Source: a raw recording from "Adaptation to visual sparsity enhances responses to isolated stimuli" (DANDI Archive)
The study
The authors use two-photon microscopy to image genetically targeted neurons of the motion-vision pathways in the optic lobe of living, head-fixed Drosophila viewing light and dark patterns. The optic lobe has repeating columns, neighbouring columns serving neighbouring points of the visual field, and ON (brightening) and OFF (darkening) pathways. They ask whether and how these neurons adapt to stimulus sparsity, that is, whether contrast changes are rare and isolated or dense.

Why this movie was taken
It is one of many recordings collected to compare cell types under different stimulus statistics, and was not chosen for what it shows. Mi1 neurons, ON-pathway medulla cells, express GCaMP6f (brighter = more calcium; R19F01 driver) in a 2-7-day-old female. Top: fluorescence. Bottom: difference from each pixel's median in this clip (grey none, white brighter, black dimmer). One plane, first minute (0-59.69 s) of 15 min; 195 frames, each averaging 4 raw frames, about 0.31 s apart at the stated 13 frames/s (the file also carries a conflicting rate of 3). Background subtracted, smoothed, fixed contrast. Stimulus identity and times, spatial scale and orientation are not recorded. Speckle is photon noise; paired black and white edges may be tissue motion, faint stripes stray stimulus light. No bleaching correction.

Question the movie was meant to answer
Does calcium in Mi1 neurons change during visual stimulation, and if so where, when and in which direction?

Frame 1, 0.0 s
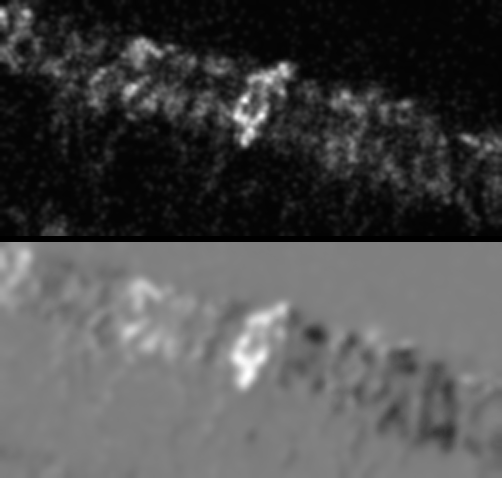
Mi1 neurons occur once per column of the medulla, so a row of them forms a map of neighbouring points in visual space. From other work, photoreceptors silence L1 lamina cells when light increases. L1's glutamate inhibits Mi1, so its loss lets Mi1 depolarize, and Mi1 then passes a cholinergic ON signal to the direction-selective T4 cells. Mi1 arborizes in several medulla layers, and calcium entering these processes is what GCaMP6f reports. The experiment asks whether Mi1's responses depend on how sparse or dense the contrast changes are.

The band crossing the field is probably a stretch of medulla neuropil, with column-sized arbors side by side and faint neurites leaving one edge. Calcium is already uneven along it. One arbor, spanning the depth of the band, is far above its own median, while columns immediately beside it are near or below theirs. Weaker elevations occupy a second group of columns and the far end on the same side, whereas many columns on the opposite side are below their medians.

Such a sharp column boundary suggests local ON drive rather than a tissue-wide change. Without stimulus timing, a single frame cannot separate a response from spontaneous activity, nor show whether calcium is rising or falling.

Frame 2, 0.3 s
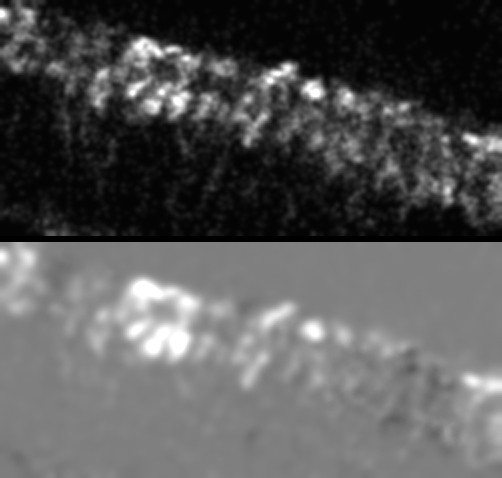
Calcium now rises in nearly every Mi1 column, while the arbor that dominated the first frame falls. Mean signal along the band climbs by about 60% within 0.3 s. The falling arbor loses about half of its excess yet stays above its median, which fits weaker ON drive followed by calcium clearance and GCaMP6f decay. The second group of columns, only mildly raised before, climbs most, along both edges of the band with a dimmer middle, probably because Mi1's branches cluster in separate layers. A compact spot just beyond the fading arbor goes from below to well above its median, the end of the band on that side also rises, and many of the low columns between return toward their medians.

So broad a rise suggests an input that many columns share, perhaps light coming on as the recording starts, while the one falling arbor shows that local drive is superimposed on it. The band moves slightly between these frames, but by much less than a column, so movement explains neither change. Without the stimulus record the cause is unproven.

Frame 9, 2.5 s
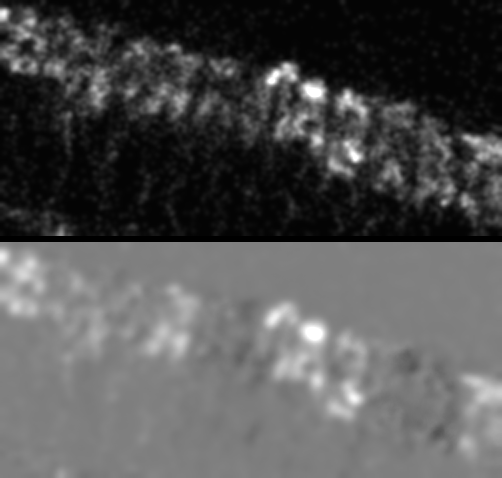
Excitation shifts from one set of Mi1 columns to another, with each set following its own time course. The second group narrows toward the columns on its inner side, which peak near 1.2 s, stay high until about 1.8 s, then fall to about a third of that excess by 2.5 s. GCaMP6f decays within a few hundred milliseconds, so such a plateau needs sustained or repeated input, and the fade probably marks calcium clearance once ON drive weakens. The first arbor recovers near 0.9 s before falling to or below its median, so its drive also comes in more than one episode.

The compact spot fades, flares again at 1.5 s and is strong once more at 2.5 s, when branches on both edges of the band are active in its own and adjacent columns, so calcium rises in separate arbor layers together. Because no single front sweeps along the columns, a patchy, changing light pattern fits better than one moving edge, though spontaneous activity remains possible.

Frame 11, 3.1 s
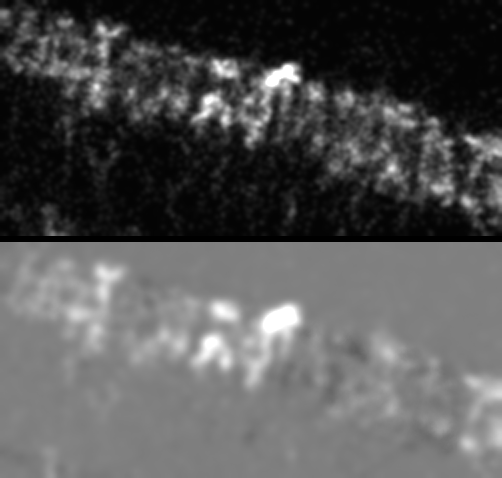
Excitation passes from one set of Mi1 columns to their neighbours within about 0.6 s. The compact spot and the columns beyond it fade, the spot's active neighbour climbs over both frames to the strongest signal in the band, and the next column on that side, at or below its median at 2.8 s, then lights up abruptly. That onset within one frame interval fits fresh depolarization.

The new column brightens together at both edges of the band, with a dim gap between. Its neighbour shows a thin bright process running from its edge cluster toward the opposite edge. This supports single Mi1 cells carrying graded depolarization along their neurites, so that calcium enters several arbor layers almost together.

These columns light in sequence, as a locally moving bright feature could make them do. Yet a separate arbor spanning the band's depth also rises at 3.1 s, while the second group weakens, so changing patches of light remain equally plausible.

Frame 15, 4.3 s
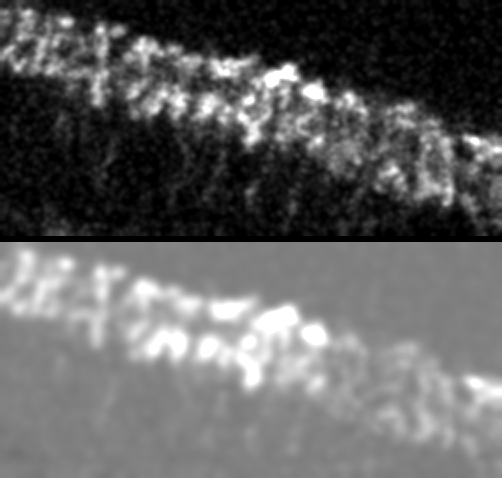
Many Mi1 columns now gain calcium together, after a lull. From 3.1 to 3.7 s the strongest columns lose much of their signal, consistent with weaker drive and calcium clearance. Columns on the quieter side rise briefly at 3.4 s, then fade. By 4.0 s only a few arbors stand out, including two just starting to rise. Within the next 0.3 s mean signal along the band jumps by about half, most strongly in two rows along its edges, as expected if many Mi1 cells depolarize at once and calcium enters the same arbor layers in each.

The rise is weaker toward the quieter side, and the arbor spanning the band's depth barely changes. Background outside the band stays nearly flat, arguing against stray light. Mi1 neurons in three other flies of this study, also recorded from the start, jump at this same time. A stimulus common to the sessions therefore explains the rise better than behaviour, spontaneous activity or a focus shift. A large bright patch or full-field brightening could recruit neighbours this way, probably through shared L1 disinhibition. This synchrony fits a moving feature less well than the earlier sequence did.

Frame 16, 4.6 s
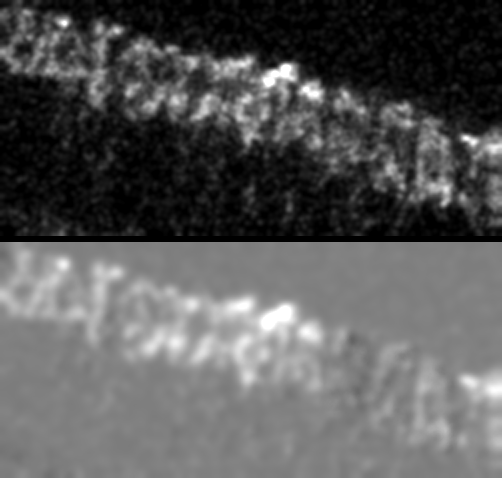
The broad calcium rise is already subsiding across most of the recruited Mi1 columns, so the common drive was probably brief. Nearly all of them fall together within 0.3 s yet stay above their medians, as expected if depolarization weakens and calcium clearance and GCaMP6f decay follow.

The decline is uneven. Clusters along the band edge that gives off the faint neurites lose most of their excess, while a cluster on the opposite edge remains the strongest signal. Slower clearance or continued input to that arbor could explain this, but so could its higher starting signal, since the difference is not scaled to baseline. The far end of the weaker side stays raised and slightly widens, so its columns probably still receive drive.

The band has also shifted slightly along its length, so the paired dark and light streaks among the weaker columns should not be read as inhibition. That sideways shift cannot explain the widespread fall, though an accompanying focus change could contribute.

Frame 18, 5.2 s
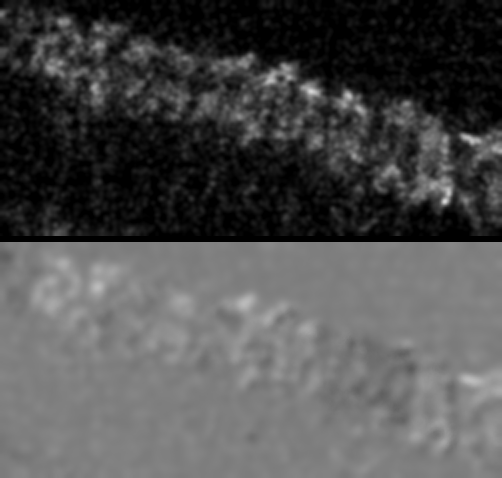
Most of the recruited Mi1 columns return close to their resting calcium over about 0.6 s, with no new set taking over. The fall is steepest in the first 0.3 s and slower afterwards, as expected if drive has largely ended and calcium clearance, filtered through GCaMP6f's decay, sets the time course. Both arbor rows dim together, so the whole cell probably repolarizes.

The cluster that stayed strongest at 4.6 s now drops almost to its neighbours' level. This favours its higher starting signal over sustained input as the reason it stood out. The far end of the weaker side also loses much of its excess, leaving mainly a thin raised process, so any continued drive there has weakened. Two arbors at the opposite end remain modestly raised.

Beside that weaker end, several columns sit slightly below their medians. Darkening could do this, because L1 would release more glutamate onto Mi1, but dark-light pairs there and elsewhere suggest that tissue movement contributes.

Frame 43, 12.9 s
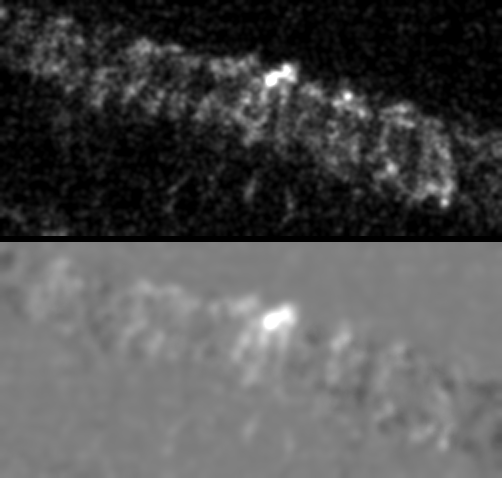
Mi1 columns fall quiet, then drive returns and concentrates on one central column. At 6.5 s this column's cluster, on the edge away from the faint neurites, sits below its median. Columns toward one end rise together in both edge rows at 7.7 s, while those toward the weaker end dip. A single neighbouring arbor stands out at 9.2 s. The central cluster is strong by 10.5 s, remains so at 11.7 s and is strongest at 12.9 s. GCaMP6f decay alone would not hold it up that long, so ON input is probably sustained or repeated.

Thin processes below the cluster rise too, suggesting that depolarization spreads through the cell. Faint neurites beyond the band also become clearer, from calcium or a small focus change.

Weaker-side columns are broadly low at 10.5 s, largely without paired bright edges, then recover. This favours a real calcium fall, perhaps from local darkening, more than the 5.2 s dip did.

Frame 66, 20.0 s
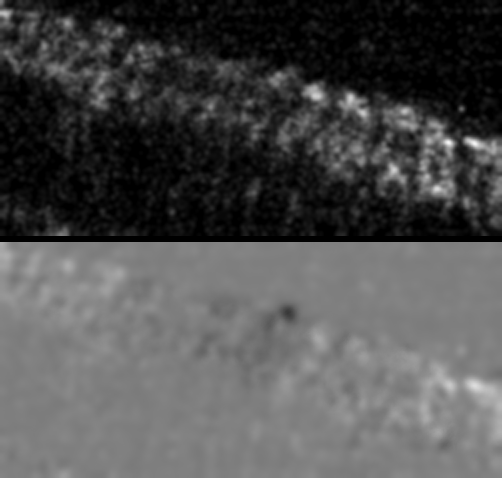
The central Mi1 column's sustained drive ends in a broader burst, after which excitation comes in brief, local episodes. At 13.2-13.5 s calcium climbs at both edges in a column beside the central cluster, and the far end on that side more than doubles, while the weaker side does not join. Two other Mi1 recordings of this study rise at about the same time, as they did near 7.7 s, so a common stimulus probably drives this burst. The central cluster is back near its median by 14.2 s, when several weaker-side columns fall below theirs in both edge rows. These mostly unpaired dips suggest a real calcium decrease, perhaps as local darkening restores L1's inhibition of Mi1.

From 14.8 s an arbor beyond these columns lights up through the band's depth, most strongly at the neurite-side edge. At 15.7 s another column, nearer the centre, takes over at both edges, while most of the column between them stays low. That contrast favours column-specific ON drive. Both have faded by 16.9 s. A rise at the same edge at 17.5 s is less certain because displaced edges suggest movement.

By 20.0 s central columns sit below their medians, while both ends are modestly raised. Spatially patterned light could produce these opposite changes, though some edge signals may reflect movement.

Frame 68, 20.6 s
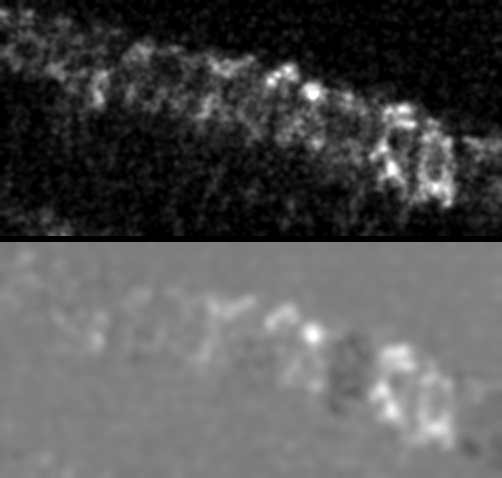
Calcium now separates sharply between Mi1 columns, with two active groups flanking a column-sized gap where it falls. The spot beside the central cluster nearly doubles its median within 0.3 s and stays high. The central cluster, well below its median at 20.0 s, reverses by 20.3 s and climbs further by 20.6 s, when the next column along the same edge joins. On the other side of the gap, two columns climb over both frames, and their branches stand out through the band's depth as depolarization probably spreads through each cell.

The columns in the gap drop from slightly raised to below their medians at many depths, without bright paired edges, while both ends of the band lose their earlier excess. Because the arbors stay in place, movement explains this poorly. A light-dark pattern could release some columns from L1's glutamate while restoring it in others; driving L1 directly does lower Mi1 calcium (PMC6079023). Surround inhibition might sharpen the contrast.

Two other Mi1 recordings of this study also rise at about 20.0 s, so a common stimulus probably sets off this episode. The stepwise recruitment could reflect a moving edge, but two frames cannot establish that.

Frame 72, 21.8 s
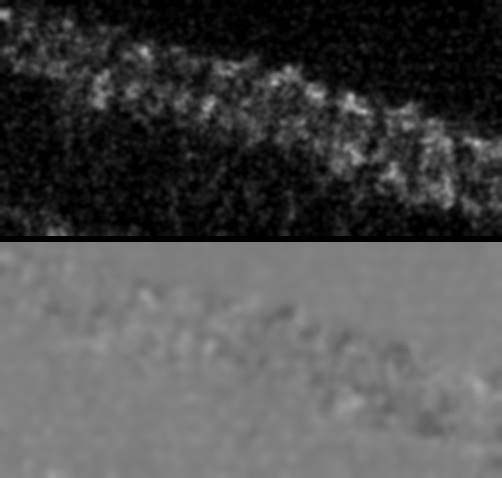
Calcium reverses between neighbouring Mi1 columns, then the whole row falls quiet. At 20.9 s both active groups have lost much of their excess while the gap stays low, so their drive has probably weakened and clearance begun. By 21.2 s the two columns flanking the gap on one side are near their medians. The gap itself now rises, mainly in the arbor branches at the edge giving off the faint neurites, and the previously low end beyond them brightens abruptly at the opposite edge.

A light-dark pattern that shifted or flipped could do this, relieving the low columns of L1's glutamate; rebound from inhibition is another possibility. Because new calcium appears on both sides of the fading pair, a single moving edge now looks less likely.

The central cluster outlasts its neighbour through 21.2 s, then fades. By 21.8 s only weak elevations remain, and several formerly active arbors sit slightly below median, though paired edges suggest some movement.

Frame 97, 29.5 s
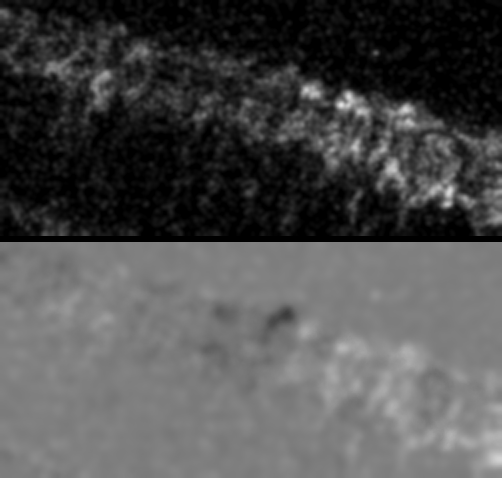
Excitation moves among the Mi1 columns toward one end of the band, while the central column that was active earlier loses calcium. Its cluster is below its median from 23.1 s, lowest at about 25.5 s when more than half its median signal is gone, and again at 28.3 and 29.5 s, probably from renewed L1 inhibition.

The endmost column lights up at both edges by 24.3 s and is dim by 25.5-25.8 s, when a single column further in is high through the band's depth. At 25.5 s the opposite end brightens too, and weaker rises step inward from it until about 26.5 s. Two other Mi1 recordings respond at about this time, so a common stimulus, probably a bright feature crossing those columns, may drive this sequence. The single column fades at 26.2 s, then returns with its two neighbours by 27.1 s. By 28.3 s the outer neighbour is strongest. Such switching with intact arbors favours column-specific ON drive, and the out-and-back order at this end argues against one steadily moving edge there.

By 29.5 s, moderate calcium is shared across this half of the band, perhaps from broader brightening or overlapping decays. Neurites are slightly clearer under this active half but not elsewhere, which fits calcium in the active cells at least as well as a focus shift.

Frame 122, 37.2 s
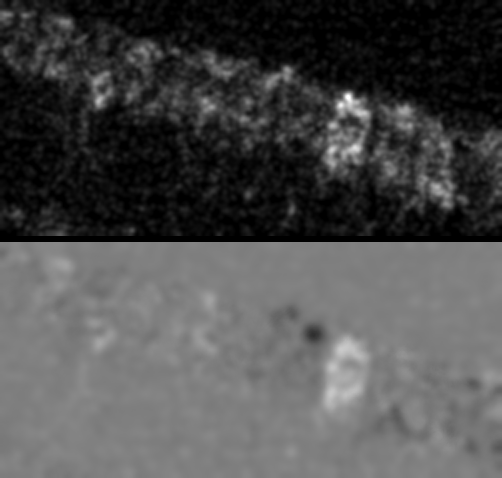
Excitation narrows from a broad, fluctuating elevation to one Mi1 column. Calcium is strongest in columns toward the weaker end at 30.5 s and weakens from 30.8 s. At 31.7 s the central cluster and spot rise, and at 32.0 s the far opposite end more than doubles, with milder rises along much of the band; this has largely gone by 33.2 s. Two other Mi1 recordings respond at the same time, so a common stimulus is likely, and the order suits a bright feature passing from the middle toward that end.

A broad rise returns on the weaker side near 34.5 s. The band's neurites as a whole do not brighten with it, so ON input explains it better than a focus shift.

One column is modestly raised at 36.0 s, mainly toward its neurite-side edge. It is strongest through the band's depth at 36.6 s and, though declining, still the most active column at 37.2 s, probably because depolarization has spread through that cell's arbors. Its inner neighbour's edge cluster falls far below median, while columns on the other side are near or slightly below theirs. This contrast favours local ON drive, perhaps a small bright patch; surround inhibition or local darkening could lower the neighbour.

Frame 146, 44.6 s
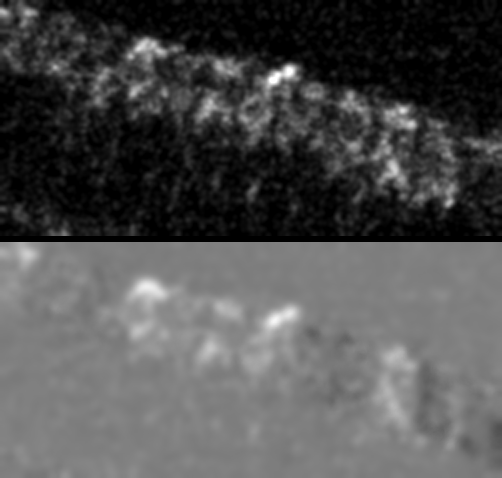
Excitation leaves the isolated Mi1 column as other columns respond together, then concentrates on its outer neighbour before appearing in the middle and on the opposite side of the band. At 37.5 s the far opposite end rises to about 2.6 times its median, the central cluster rises with it and the spot follows at 37.8 s, while the isolated column fades to near its median by 38.2-38.5 s. Two other Mi1 recordings rise at the same time, so a common stimulus probably drove this.

At 40.9 s the outer neighbour is high through the band's depth while the formerly isolated column falls below its median at many depths, and is still low at 42.2 s. This reversal with arbors in place fits light moving off one column and onto the next, with darkening restoring L1 inhibition, though surround inhibition could also lower it. At 42.2 s a strong neurite-side rise further out comes with brighter neurites beneath it but not elsewhere, so calcium in those cells is likelier than a general focus shift. The low column flares at 42.8 s, then subsides as the outer neighbour strengthens at both edges by 43.4 s.

At 44.3 s the opposite end rises again, and by 44.6 s the central cluster and a column farther along are strongly active, with weaker rises between them. The other recordings again respond at 44.0-44.3 s, and the order suits a bright feature travelling inward.

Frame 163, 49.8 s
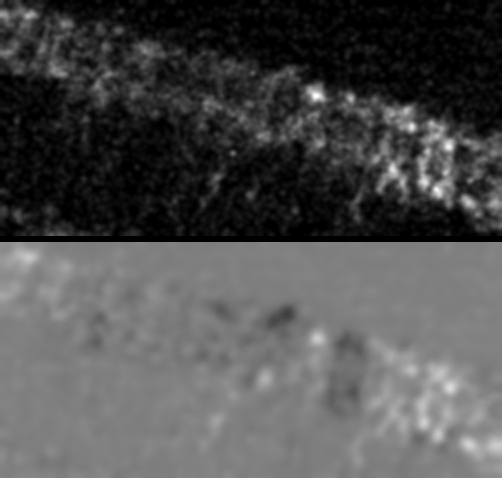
Excitation leaves the central and opposite-side Mi1 columns and returns to the end of the band by the previously active outer neighbour. The central cluster peaks at 44.9 s, at about twice its median, and the next responsive column inward of the outer neighbour rises at 45.2 s, so the spread begun at the opposite end continues. These groups have largely faded by 45.5-45.8 s, as expected when ON drive is brief. By 46.5 s the spot beside the central cluster brightens, while the column just beyond the outer neighbour is low through its depth. At 47.4 s this column and the outer neighbour are both low, while the endmost columns rise. At 48.9 s the outer neighbour lights mainly at its neurite-side edge, and by 49.2 s at both edges. By 49.8 s the low column has reversed, with its arbor strongly active through the band's depth. The central cluster and the column between these groups are now below their medians.

Repeated lows in the column beyond the outer neighbour make calcium loss likelier than the movement I suggested for the dark strip at 44.6 s. Shifting light and dark patches could release some columns from L1 inhibition while restoring it in others.

At 49.8 s the opposite end also rises, as it does in about every sixth second, when two other Mi1 recordings respond too.

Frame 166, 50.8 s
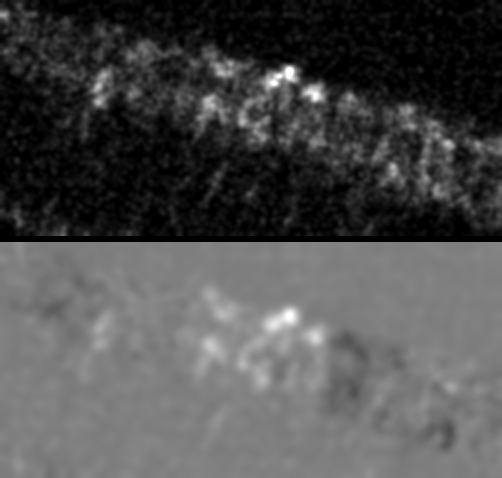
Drive moves into the central Mi1 columns from the opposite end of the band, as the group at the other end loses calcium. The opposite end, raised at 49.8 s, is followed by the columns inward of it and then the central cluster, which climbs from below its median to slightly above it by 50.2 s, is strongest at 50.5 s at about twice its median and has begun to fall by 50.8 s, when the spot beside it is rising. Branches through the depth of the central column rise with it, and a column farther along brightens at both edges, so whole cells are probably depolarizing. The other group is still high at 50.2 s and then subsides to near or below median, as calcium clearance and GCaMP6f decay follow weaker drive.

The column between the two groups stays low, weakening only partly at 50.2 s. The inward order suits a bright feature sweeping from the opposite end, in which case this column may simply not have been reached; separate patches remain possible. Local darkness or surround inhibition could hold it down. Two other Mi1 recordings rise at 49.8-50.2 s, so the drive to the opposite end and centre is probably a common stimulus.

Toward the opposite end, one arbor and its neurite emerge at 50.8 s, when a focus change could contribute.

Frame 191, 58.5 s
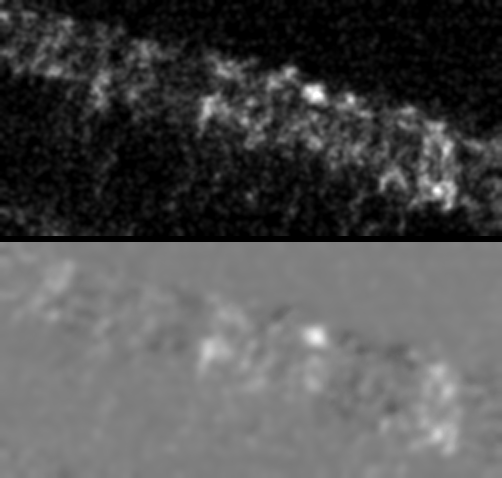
Calcium reverses in Mi1 columns that had been low, so their dips were not a fixed property of those cells. The previously suppressed intervening column is active at both edges by 51.1-51.4 s, just after the spot and central cluster, which fits a bright feature passing inward column by column better than separate patches. The central column weakens by 52.0 s, while a column toward the end of the band falls far below its median through its depth and is still partly low at 53.2 s. The intervening column, near its median by then, is strongly active again at about 54-55 s. The low end column reverses by 56.0 s, mainly at its neurite-side edge.

At 56.3 s the central cluster flares, and at 56.6 s the far opposite end more than doubles, with a group of columns between also raised. Two other Mi1 recordings respond at 56.3 s, so this is probably a common stimulus, here moving outward. Most columns are at or slightly below median at 57.2 s.

By 58.5 s the end column is raised at both edges and the spot beside the central cluster is strongest, while the central cluster is not raised. Local light-dark changes, relieving and restoring L1 inhibition, probably explain these column-specific reversals, although rebound could contribute and the columns toward this end do not share the common schedule.

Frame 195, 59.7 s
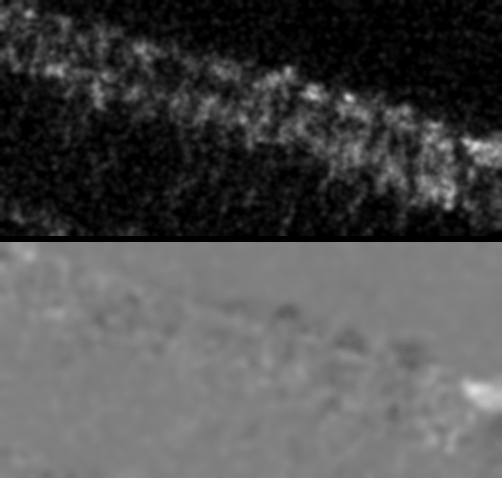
Excitation passes from the end Mi1 column to the column just beyond it, as most of the row returns toward resting calcium. The end column peaks at 58.8 s, with its arbor outlined through the band's depth and its neurite visible, then declines over about 0.9 s. The spot beside the central cluster also fades, consistent with ended drive and calcium clearance.

At 59.4 s calcium rises abruptly in the outermost visible column and stays high at 59.7 s. This rise is confined to the edge away from the neurites, and signal deeper in that column is slightly low by the end. Other branches may lie outside the plane, so whole-cell depolarization is not shown here. A moving bright feature or separate patches could explain the handover.

A column between the spot and the end dips at 59.1 s and recovers within 0.3 s, perhaps through brief L1 inhibition. Weak lows along the same edge at 59.7 s may include a focus shift.

Over this minute, Mi1 calcium rises and falls column by column. On the opposite and central side, recurrent bursts about 6 s apart match the timing in two other flies, so they were probably visually driven. The end columns seen here do not share that schedule, and the cause of their activity remains unproven.

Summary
Mi1 neurons repeat once per medulla column, so the row maps neighbouring points in visual space. From other work, brightening silences L1, relieving Mi1 of glutamatergic inhibition (PMC6845231); Mi1 then depolarizes and excites T4. Calcium is highest in the first 5 s: nearly every column rises at 0.3 s, active groups then take turns, and at 4.3 s mean signal along the band jumps by about half before subsiding by 5.2 s. After that, activity takes two forms. Toward one end and the centre, short bursts recur near 7.7, 13.2, 20.3, 25.5, 32.0, 37.5, 44.3, 49.8 and 56.6 s, about 6 s apart. Some pass along the row within about a second, inward from that end at 25.5, 44.3 and 49.8 s and toward it at 32.0 and 56.6 s, as a moving bright feature could make them do. Toward the other end, single columns or pairs switch on and off without that schedule. The central cluster also stays high from about 10 to 13.5 s. Most other episodes fade within about a second, as expected from brief drive, calcium clearance and GCaMP6f decay.

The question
Calcium in Mi1 clearly changes, in both directions, within column-sized arbors and often in both edge rows. Increases are clearest at 0.3, 4.3, 20.6, 36.6 and 44.9 s; decreases include the central cluster at 25.5 s, the gap at 20.6 s and the end columns near 46-47 s. The stimulus record is missing, but Mi1 neurons in three other flies also jump at 4.3 s, and two of them repeat the later bursts at nearly the same times. Spontaneous activity and behaviour should not share a clock across flies, and background light stays nearly flat, so these bursts are probably visually driven. The less regular activity toward the other end does not match those flies; local stimuli or spontaneous activity could cause it. Arbors stay in place and baseline does not fall steadily after the first seconds, so movement and bleaching are not the main cause. The movie cannot say which stimulus was shown or test adaptation to sparsity.

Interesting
1. Mi1 columns fall below their medians beside active neighbours (20.6, 37.2 s), and the central cluster loses more than half its median signal at 25.5 s. Mi1 may hold resting calcium that local darkening or surround inhibition lowers; driving L1 does lower Mi1 calcium (PMC6079023). I am fairly confident of the dips, but not of the mechanism here. Single bright and dark spots of varied size, with and without blocking L1 output or glutamate-gated chloride channels, could separate these.

2. One end of the row follows the clock shared with other flies, while the other end does not. Its columns may view parts of the scene that the common feature does not reach, or see a different local pattern. I am confident of the difference, unsure why. Mapping each column's receptive field and then repeating the sequence in darkness would test this.

3. Some columns brighten through their depth, whereas the outermost rises only at one edge at 59.7 s. Calcium may be regulated separately in different arbor layers, but branches outside the plane could equally explain it, so my confidence is low. Fast volumetric imaging of single labelled Mi1 cells, with a voltage indicator, would help.

